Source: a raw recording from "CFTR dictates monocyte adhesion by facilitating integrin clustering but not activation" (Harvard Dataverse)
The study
The authors ask how CFTR, the protein mutated in cystic fibrosis, affects monocyte adhesion. Flow-chamber recordings were made on three days, with or without the chemokine CCL2 and with 0, 10 or 50 µM CFTR inhibitor, so that cell behaviour could be compared between conditions.

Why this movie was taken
It is one of several 'Adherence' fields with CCL2 and 10 µM CFTR inhibitor (compound and timing not recorded); 'Adherence' names the assay, not what each cell does. The cells are monocytes of unrecorded source (other folders use human blood monocytes). The paper describes a chamber coated with P-selectin and ICAM-1. The image is transmitted light with DIC-like relief; nothing is fluorescent and integrins are not labelled. Dark bands at top and bottom appear to be channel walls. Single panel, 512 x 512 px, about 0.97 µm per pixel (inferred). All 30 raw frames are shown, 0.1 s apart (inferred), 0 to 2.9 s, with fixed contrast and no registration. No addition during the movie is recorded. Flow direction (right to left in most recordings of the study), shear stress and time since perfusion began are not recorded for this file. Cell density differs between fields. The field was not chosen for what it shows and may be uneventful.

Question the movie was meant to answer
Over about 3 s, which cells in this field stay in place and which, if any, move, and how?

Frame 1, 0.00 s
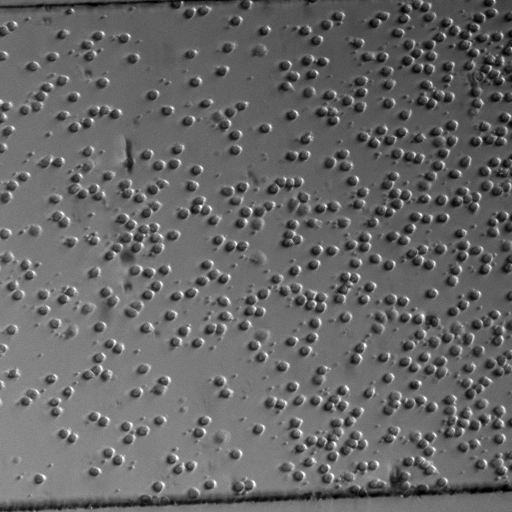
Monocytes are lying on the floor of a flow chamber that stands in for an inflamed vessel wall, described in the paper as coated with P-selectin and ICAM-1. In other work, PSGL-1 on the monocyte forms short-lived bonds with P-selectin that let the cell tether and roll. CCL2 then signals through CCR2 to activate β2 integrins such as LFA-1, which grip ICAM-1 and stop the cell. CFTR is an anion channel, and the experiment asks whether inhibiting it (here at 10 µM) alters that step from rolling to arrest. Integrin state can only be inferred from how cells move.

At this moment hundreds of monocytes occupy the surface, singly and in pairs, chains and small clusters, more densely toward one end of the channel. That end may be upstream, but the flow direction is unrecorded. Most cells are compact and round, so few have visibly spread; a few have irregular edges. Some broader, fainter cells could be flattened, dying or out of focus, and the small particles among them are probably platelets or debris.

A single frame cannot separate firmly arrested cells from slow rollers or cells that have merely settled. Displacement over the next 3 s will be the test.

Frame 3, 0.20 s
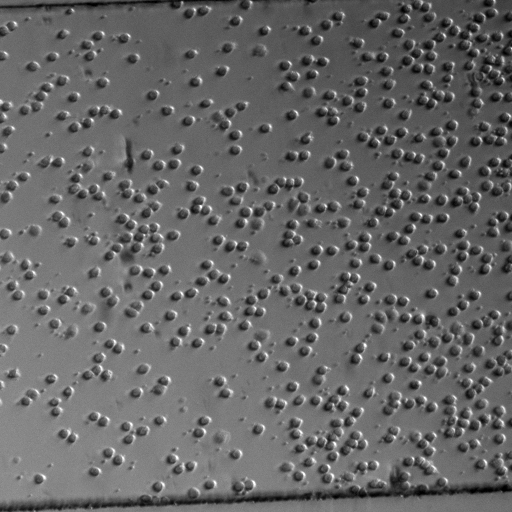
The monocytes hold their positions over this first 0.2 s while fluid moves over them. Singles, chains and clusters keep the same spacing, and none visibly rolls, detaches or arrives. Most of the small particles among them are fixed too, but three faint ones, widely separated across the channel, each drift 6 to 8 µm from the crowded end toward the sparser end. Three separate particles moving the same way at the same speed, about 25 to 30 µm/s, are most simply carried by flow, which makes the crowded end the upstream one.

An unbound monocyte resting at the floor should travel at a comparable speed and would already have moved several micrometres, so the stationary cells are being held. The flow is slow, however. If the particles ride within a few micrometres of the floor, which is a guess, the shear stress is probably a few tenths of a dyn/cm² at most, and the load on each cell is small.

Slow rolling is not yet excluded: at a few micrometres per second it would amount to about a micrometre or less here. The hold fits integrin-mediated arrest on ICAM-1, but it also fits cells paused on P-selectin bonds.

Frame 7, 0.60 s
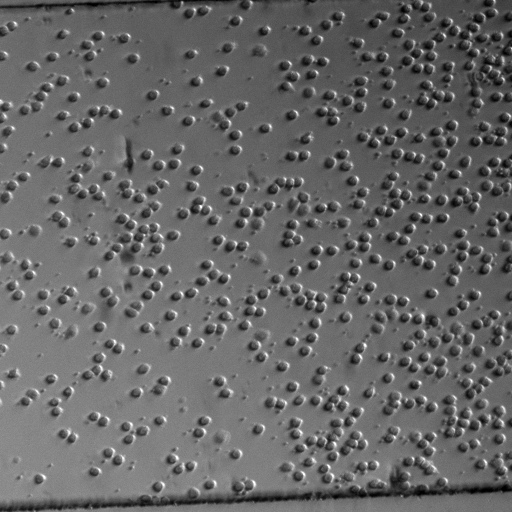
The monocytes are still holding their places against a flow that slackens and begins to recover. The three carried particles slow together to about 15 µm/s near 0.4 to 0.5 s and then speed up again, so the flow pulsates across the whole field. Singles, pairs and chains keep their spacing, and no cell rolls, detaches or lands.

One isolated monocyte responds to the slackening. It shifts upstream by about half a micrometre over this interval and comes to rest there, without letting go. A cell pulled back against the flow when drag falls is probably held on a compliant attachment, such as stretched microvilli; in other work on neutrophils, microvilli pulled by selectin bonds stretch viscoelastically (PMC8230032). Hardly any other cell shifts measurably, so most are held more stiffly.

A monocyte rolling steadily at 5 µm/s would have moved about 3 µm since the start, roughly a quarter of its diameter, and should be shifting relative to its neighbours. Firm β2-integrin adhesion to ICAM-1 is a reasonable guess for many cells, but many selectin bonds under a weak load could also hold them. Without a matched uninhibited field, this says nothing about the effect of CFTR inhibition.

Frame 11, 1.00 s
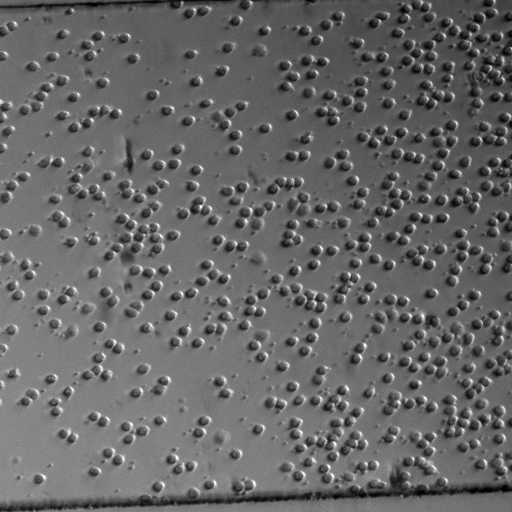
The monocytes remain in place through the first full second as the flow rises and falls again. The carried particles quicken to about 30 µm/s near 0.8 s and slow to about 20 µm/s by 1.0 s, while singles, touching pairs and chains keep the same positions and contacts. The compliantly held monocyte eases downstream by about 0.2 µm just after the faster pulse and does not let go. Sustained rolling at even 2 to 3 µm/s should now show as a shift of 2 to 3 µm, and no cell shows it.

The number of cells adds a second argument. In other work, loaded P-selectin–PSGL-1 bonds usually last from a fraction of a second to about a second, and rolling cells pause and step independently. With flow running, hundreds of cells would be unlikely to pause together this long on a few selectin bonds each, so β2-integrin arrest on ICAM-1 is the likelier explanation for most. The weak flow leaves an alternative: in other work, neutrophils held firmly on dense P-selectin alone, without chemokine (PMC5291781).

The cells' unchanged outlines say little about activation, because spreading usually takes minutes.

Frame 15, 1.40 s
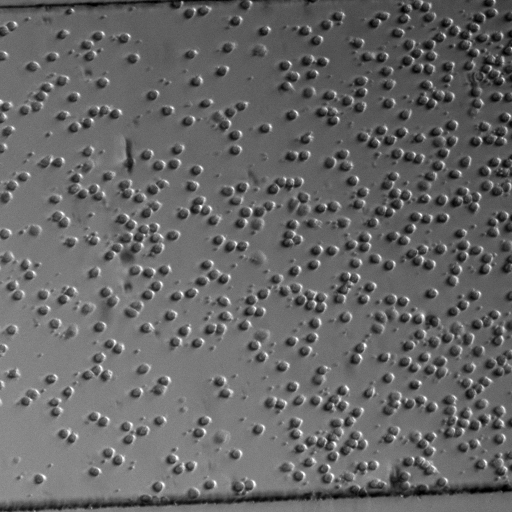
The monocytes keep their places through 1.40 s while the flow first ebbs and then starts to rise. The carried particles slow to about 17 µm/s near 1.1 s and recover to nearly 30 µm/s by 1.4 s. As the flow ebbs, the compliantly held monocyte drifts upstream again, to nearly 1 µm from its starting place at 1.2 s, and as the flow rises it begins to move back. Its repeated, slightly delayed response to the flow marks it as loaded and still attached.

One monocyte touching a side wall starts to slip downstream, by only about 0.2 to 0.3 µm so far. The other singles, pairs and dense clusters show no visible slip, turn, loss or gain of a cell, and the broad, faint cells stay put too. A cell creeping steadily at 2 µm/s since the start would now have moved nearly 3 µm, which none has.

The longer hold under moving fluid strengthens the case for β2-integrin arrest in most cells, because brief P-selectin bonds should have let some step forward. The load is weak and varies from moment to moment, so the bonds are being tested only gently.

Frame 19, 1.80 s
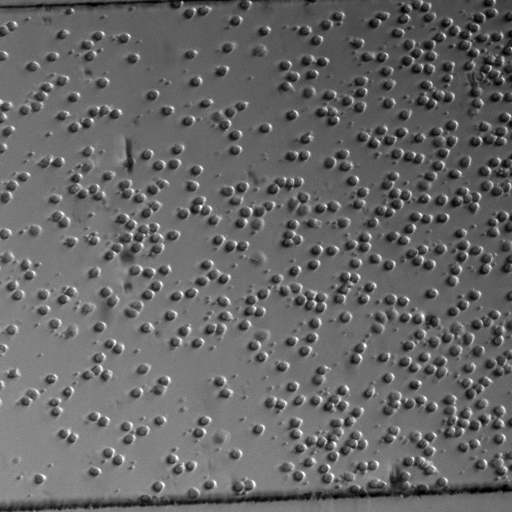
The monocytes now meet the strongest flow so far, and nearly all hold. The carried particles accelerate together from just under 30 to about 45 µm/s between 1.4 and 1.8 s, so the drag on the bound cells rises by roughly half. The compliantly held monocyte is pulled back downstream by about 0.4 µm, and the monocyte touching a side wall creeps downstream by a similar distance, near 1 µm/s. No other cell visibly steps, turns, detaches or arrives.

This pulse is a small natural test of attachment. Isolated monocytes hold as well as those in chains and clusters, so shielding by neighbours does not explain the hold; each cell is probably held by its own bonds, most likely β2 integrin to ICAM-1. The two cells that yield are exceptions among hundreds. The one beside the wall moves although shear is normally weaker there, which suggests its attachment is looser, perhaps a few selectin bonds being replaced in turn. Even at its fastest this flow is slow, so resistance to ordinary venular shear is not tested.

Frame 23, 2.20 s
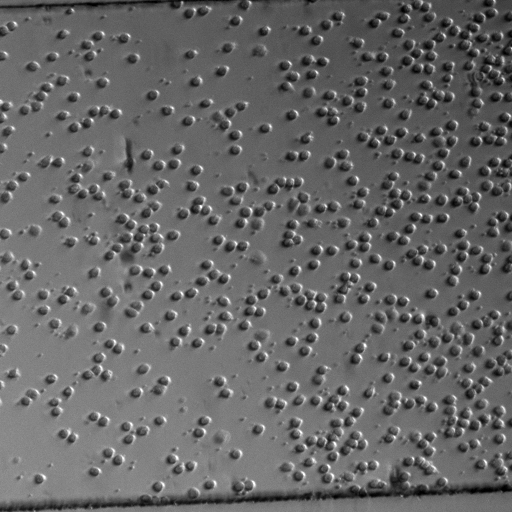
The monocytes are still holding through 2.20 s under a sustained faster flow of about 35 to 45 µm/s. Singles, pairs and clusters keep their spacing and no cell leaves or lands; one of the three carried particles passes out of the field downstream. The wall-side monocyte creeps on until about 2.1 s, reaching roughly 1 µm from its start. The compliantly held monocyte stays within about 0.2 µm of where the pulse pushed it and does not run on downstream, as a cell stretched to a new balance would. Over the movie so far, net creep of almost every other cell is below about 0.15 µm/s.

That limit bears on an intermediate state. In other work, partly activated β2 integrin on ICAM-1 slows selectin rolling (PMC10164934), often to a few micrometres per second, whereas fully engaged integrin stops the cell. Persistent slow rolling of that kind is therefore unlikely for most cells here, and they are probably past it and arrested. CCL2 could have driven that change, but any such step happened before recording began, so the movie cannot show whether CFTR inhibition altered it.

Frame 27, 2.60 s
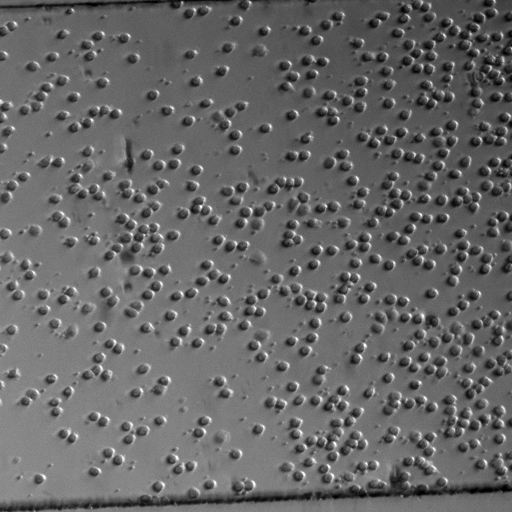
The monocytes still hold their places through 2.60 s as the flow falls from about 35 to 20 µm/s. Singles, pairs and clusters keep the same contacts, and no cell detaches or lands. The wall-side monocyte has stopped creeping and keeps its new position about 1 µm downstream, so it slipped and held again without rolling on.

The number of cells makes the absence of loss informative. Roughly 500 monocytes watched for 2.6 s with no visible detachment gives over 1,000 cell-seconds, so if they behave alike, the average attachment probably lasts minutes under this flow. Many selectin bonds re-forming in turn can also keep a cell attached that long, but such a cell would normally creep forward as bonds break at its rear. Attachment without creep in nearly all cells is what β2-integrin arrest on ICAM-1 would produce. A freed cell would have been carried off at tens of micrometres per second and missed by its neighbours, so this count does measure bond survival, although only under a weak load.

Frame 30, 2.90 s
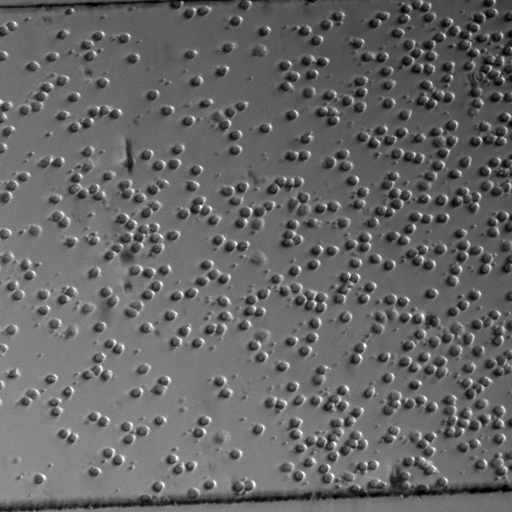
The monocytes end the recording almost exactly where they began, as the flow nearly stops. The two carried particles still in the field slow together to about 3 µm/s by 2.90 s. Released from most of its load, the compliantly held monocyte recoils upstream by nearly half a micrometre, again without letting go. Singles, pairs, chains and clusters hold their places, and no cell detaches or lands.

The answer for this field is that essentially all cells stay put while fluid passes slowly over them. The exceptions move about a micrometre or less: one rocks with the flow, one beside a side wall slipped and held, and another has shifted about 0.8 µm across the flow, too little to separate crawling from turning or a change of shape. Ordinary crawling, at several micrometres per minute in other work, would be hard to see in 3 s.

β2-integrin arrest on ICAM-1 remains the likeliest explanation for most cells, with dense selectin bonding under weak load as the alternative. The resident cells are also a selected group: monocytes that never tethered, or that rolled away earlier, would already be gone. Their stillness shows that attachment is possible with the inhibitor present, but not how often it succeeds. Any effect of CFTR inhibition would have to come from attachment counts, rolling and detachment under known shear, compared with matched uninhibited fields.

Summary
Monocytes lie on a chamber floor described in the paper as coated with P-selectin and ICAM-1. In other work, PSGL-1 bonds to P-selectin let monocytes tether and roll, then CCL2 signalling through CCR2 activates β2 integrins, which grip ICAM-1 and arrest the cell. The experiment tests whether inhibiting the anion channel CFTR alters this process; a related paper reports that CFTR-deficient monocytes fail in integrin clustering rather than activation (PMC13685610).

At 0.00 s, roughly 500 mostly round monocytes already occupied the surface, so their capture came earlier. Fluid was moving over them: three small particles far apart drifted together from the crowded end toward the sparse end at about 28 µm/s on average. Their speed fell to about 15 µm/s near 0.4 to 0.5 s, rose to about 45 µm/s near 1.7 s, and dropped almost to zero by 2.90 s. Nearly all monocytes held throughout, with net creep below about 0.15 µm/s. One rocked by up to about 1 µm in time with the flow, shifting upstream whenever it slackened, as expected of a loaded, compliant attachment. Another, beside a side wall, slipped about 1 µm downstream between about 1.0 and 2.1 s and held again. Integrin-mediated arrest is the likeliest explanation for most cells, although the flow is weak.

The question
Essentially all monocytes stay in place, and none rolls steadily, detaches or arrives. The exceptions are the rocking cell, the wall-side slip, and one cell that shifted about 0.8 µm across the flow by an unclear mechanism. The movie answers this descriptive question clearly; ordinary crawling could be missed.

It answers why the cells stay only partly. Unbound cells would have been carried away, so the cells are attached. Shear is not recorded, and because the height of the drifting particles is unknown it can only be guessed at a few tenths of a dyn/cm² or less. Integrins are unlabelled, and selectin bonds alone can hold neutrophils firmly on dense P-selectin (PMC5291781). Other fields of the same day favour a chemokine-dependent hold: two more fields with CCL2 and the inhibitor had few rolling cells (4 of about 310 and 5 to 7 of about 125), whereas a field with the inhibitor but no CCL2 had more than 50 of about 130 rolling, mostly at 2 to 5 µm/s. Flow and density were not matched, so this is only suggestive. A CFTR effect cannot be read from this field, and cells that failed to attach may already be gone.

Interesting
1. Monocytes are about twice as dense toward the upstream end, which the drifting particles now identify. Cells bound upstream may have depleted the supply, or the coating or settling may be uneven. The gradient is clear, its cause unknown. Imaging the whole channel with flow reversed, and staining the coating, would separate these.

2. Many monocytes sit in pairs, short chains and clusters, yet cells with a close neighbour are no more common than random placement at this density would give. Capture of monocytes by bound ones, for example through L-selectin and PSGL-1, is therefore not needed to explain the contacts, though it is not excluded. Filming arrival and blocking L-selectin would test it.

3. One monocyte rocks with the flow while hundreds do not. It may hang on stretched microvilli or a few selectin bonds, which in neutrophils behave viscoelastically (PMC8230032), while its neighbours are held by many integrin bonds. The rocking is clear; the bond type is a guess. Stepping the flow while blocking P-selectin or β2 integrin would test it.

